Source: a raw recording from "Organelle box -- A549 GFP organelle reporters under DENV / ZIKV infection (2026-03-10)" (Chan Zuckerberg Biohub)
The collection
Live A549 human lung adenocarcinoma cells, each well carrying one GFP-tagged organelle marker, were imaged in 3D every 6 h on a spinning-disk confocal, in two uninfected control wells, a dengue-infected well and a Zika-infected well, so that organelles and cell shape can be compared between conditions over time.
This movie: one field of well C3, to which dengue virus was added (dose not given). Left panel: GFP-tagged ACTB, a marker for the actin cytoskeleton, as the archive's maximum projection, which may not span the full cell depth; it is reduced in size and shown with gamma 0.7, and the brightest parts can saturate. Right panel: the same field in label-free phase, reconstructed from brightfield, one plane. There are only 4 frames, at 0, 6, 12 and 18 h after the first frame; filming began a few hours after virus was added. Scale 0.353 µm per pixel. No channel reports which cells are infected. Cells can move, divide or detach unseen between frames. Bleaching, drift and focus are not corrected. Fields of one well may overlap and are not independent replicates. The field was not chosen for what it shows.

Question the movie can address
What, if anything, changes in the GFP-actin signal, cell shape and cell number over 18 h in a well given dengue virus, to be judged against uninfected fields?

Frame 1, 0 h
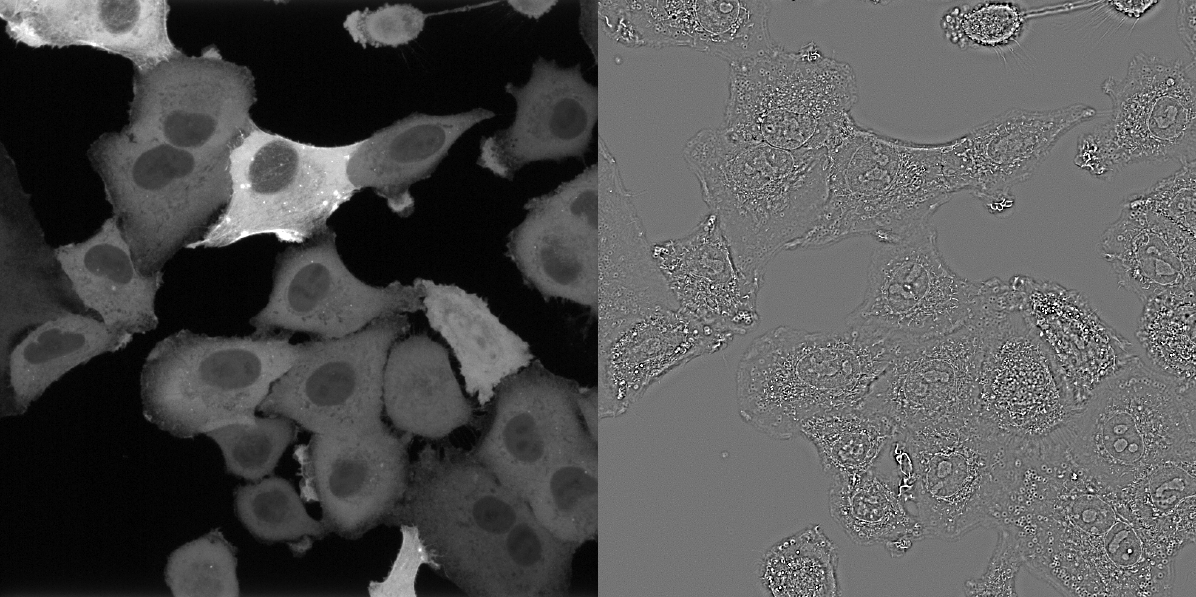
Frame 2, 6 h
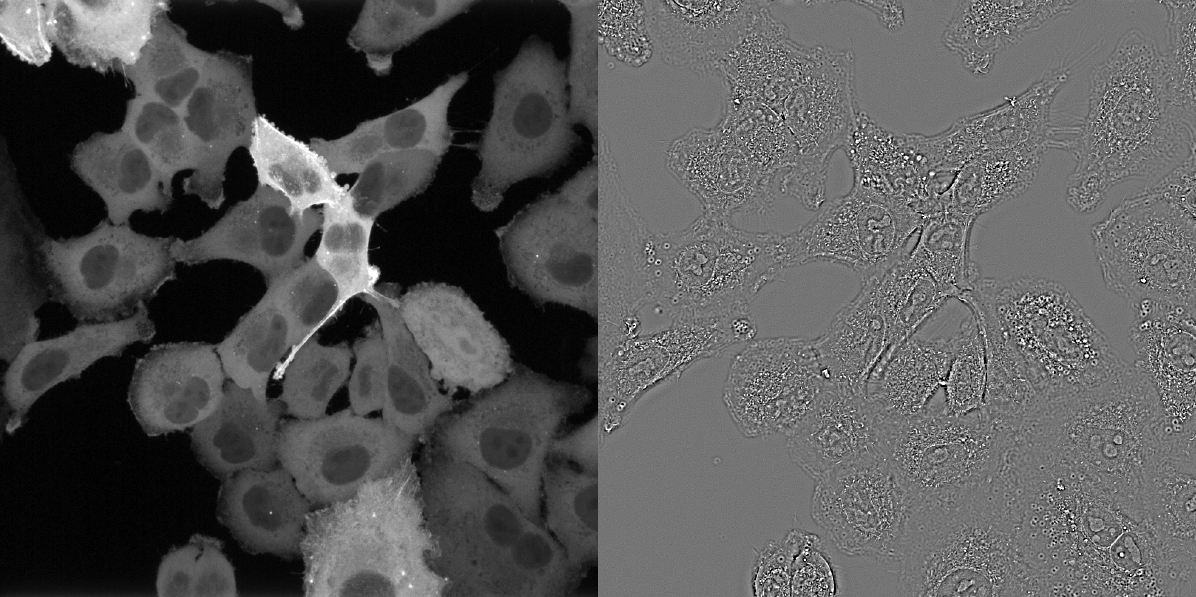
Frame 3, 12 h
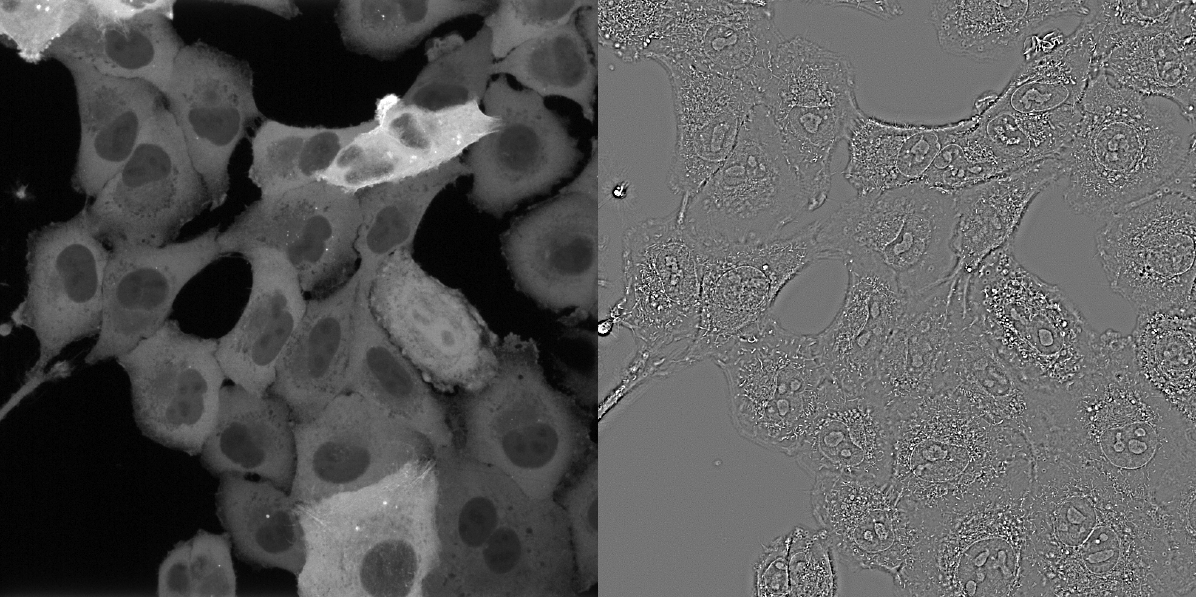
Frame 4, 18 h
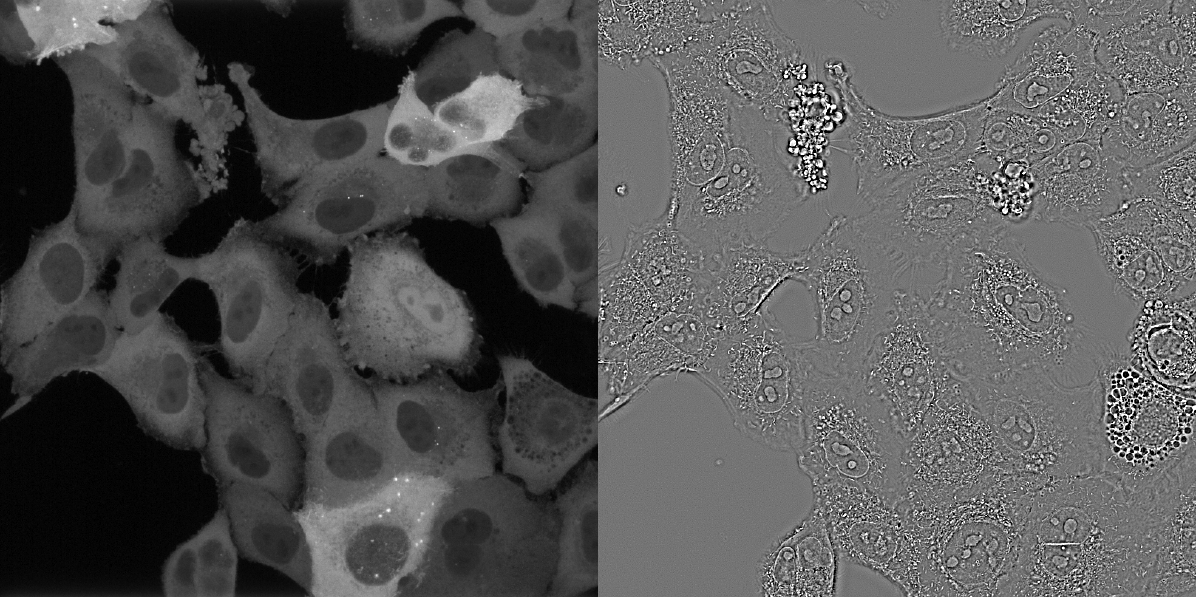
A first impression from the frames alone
Two adjoining cells packed with clear, GFP-excluding vacuoles at 18 h. Seen: one cell is filled around its nucleus with round clear vacuoles, mostly 1-3 µm, that appear as dark holes in GFP-ACTB; its neighbour also has enlarged vacuoles. No cell in this area looked like this at 12 h, although cells may have crossed the edge. My earlier notes found no match in four uninfected fields. Known: flaviviruses remodel ER membranes, and Zika can cause ER-linked vacuolation in other cells. Inference: swollen ER, endolysosomes or macropinosomes are all possible. That the two cells adjoin could reflect shared lineage, local viral spread or shared local stress. The dengue link is unproven.

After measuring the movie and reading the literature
One cell fills with clear vacuoles by 18 h
In a well given dengue virus, one human lung cell that looked ordinary at 12 h was packed with small clear bubbles at 18 h, but it is a single cell and nothing in the movie shows whether it was infected.

No test of cause could be run: the movie has no infection, ER, lysosome or lipid marker. What follows concerns one cell.

At 18 h, one cell at the right edge of this dengue-well field is full of small round clear bubbles. They form a belt round the nucleus and leave a thin outer margin free. Their dark cores measure about 1-2.4 µm, median 1.4 µm. The actin-GFP image, a separate channel, is dimmer at the same places: hole-to-ring ratio 0.90, outside the range from 300 random displacements (0.96-1.06). So these are spaces that exclude cytoplasm, not ripples of the phase reconstruction. A maximum projection would hide such holes, not create them; the dip is shallow for that reason. Their interiors are dark in phase while nucleoli and ordinary granules are bright, which suggests watery content, but one plane cannot rule out fat.

It is probably a cell already in view. At 12 h a cell with sharp nucleoli sat there, with a granular patch beside its nucleus that could be an ordinary Golgi region, and its neighbours keep their arrangement. About the same area held 2 holes at 12 h and 39 at 18 h. With no frame between, the exact time course is unknown.

The second cell does not hold up as packed: 4 holes at 18 h, 9 in a similar box at 12 h. It has a few enlarged vesicles and a cleft round its nucleus, but almost no GFP, so GFP exclusion cannot be tested.

Across six detector settings this cell ranks first in all 24 frames of six movies, 11-18 holes per 20 µm box against 5-13 for the runner-up, always a blebbing cell in a Zika field. The loose settings separate it only modestly. No packed cell was seen in the other dengue field, two Zika fields or two uninfected fields.

The dengue link stays open. A milder field-wide rise in dark holes appears in four virus-well fields and not in two uninfected ones, but bright dots move the same way and the dengue rises are small, so I do not claim it. The nearest opened work is a review of Zika-induced ER-derived vacuolation; dengue vacuolates blood monocytes, where a quarter of mock cells do so too. Ten searches found no report for dengue in A549, but the main Zika paper could not be opened. Sporadic stress, early death and viral ER swelling all remain. The deciding step is a blind count over all fields, then dengue antigen with ER, lysosome and lipid markers.

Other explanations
(a) Sporadic or stress-related vacuolation unrelated to virus, about 0.4. For: a single cell; a Zika-well cell shows a few clear vacuoles at one time point. Against: none in eight uninfected frames, but two fields cannot exclude a rare event.
(b) Early dying cell or a local insult shared with the altered neighbour, about 0.2, overlapping with the others. For: nucleoli not visible in phase at 18 h, neighbour with perinuclear cleft, debris clusters elsewhere in the field at 18 h. Against: GFP retained, cell spread. The nucleus may merely be out of the phase plane.
(c) Lipid droplets, about 0.15. For: round, GFP-excluding and sharply bounded; droplets are remodelled by flaviviruses (PMC12621716, abstract only), and phase sign in one plane depends on focus. Against: dark where nucleoli and ordinary granules are bright.
(d) Reconstruction or projection artefact, below 0.03 for the holes themselves: GFP is a separate channel and dips at the same places.
(e) A different cell replaced the 12 h one, about 0.1. Against: neighbours keep their arrangement.

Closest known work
Nearest opened: PMC6971992 (review): Zika causes extensive ER-derived cytoplasmic vacuoles and paraptosis-like death, citing Monel et al. 2017. Same: many cytoplasmic vacuoles in cultured cells. Differs: Zika, and ER origin shown.
PMC8121593 (opened): dengue, vacuolated monocytes in blood culture, 82.5% against 24.1% in mock at 24 h. Same virus; differs: phagocytes, and mock cells vacuolate too.
PMC9555206 (opened): Zika vacuoles in neural progenitors; it cites HeLa cells, fibroblasts and astrocytes. PMC7508361 (opened): Zika vacuolation in human myoblasts at 48 h. Both differ in virus and cell.
PMC1082913 (abstract only): huge vacuoles in dengue-exposed monocytes by phagocytosis and macropinocytosis.
PMC5470047 (Monel et al.): not available; whether it tested dengue was not checked.
Left as new: only the live before/after view of one vacuolated A549 cell in a dengue-given well, infection unknown.

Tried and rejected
Packed second cell: rejected on count. Neighbour lost its GFP by lysis: rejected, near background already at 6 h; faint GFP (about 20-38 grey) at 12 h over parts of it is unexplained and may be an overlapping cell.
Nuclear/cytoplasmic GFP ratios: not used; hand-placed boxes, frame 2 point misplaced (1.74).
Nucleus finder: failed. First gallery script crashed.
Field-wide trend, found afterwards and not claimed: with the target and rough patches masked, dark-hole density from 0 to 18 h rose in 4 of 4 virus-well fields (25.0 to 28.1, 27.0 to 30.7, 27.4 to 43.0, 25.7 to 33.8 per 10,000 µm²) and fell in 2 of 2 uninfected (28.4 to 12.6, 28.3 to 23.4). Against it: bright dots moved the same way in all six fields, the dengue rises are small, uninfected1_14 was higher at 12 h (29.5) than either dengue field, and there is one well per virus. It may be general texture.
Correction to my first draft: the strict count of 9 against 4 depended on settings; the sweep gives 11 against 6 or 12 against 5. Limit reached before DENV_1, DENV_13 and two uninfected fields.

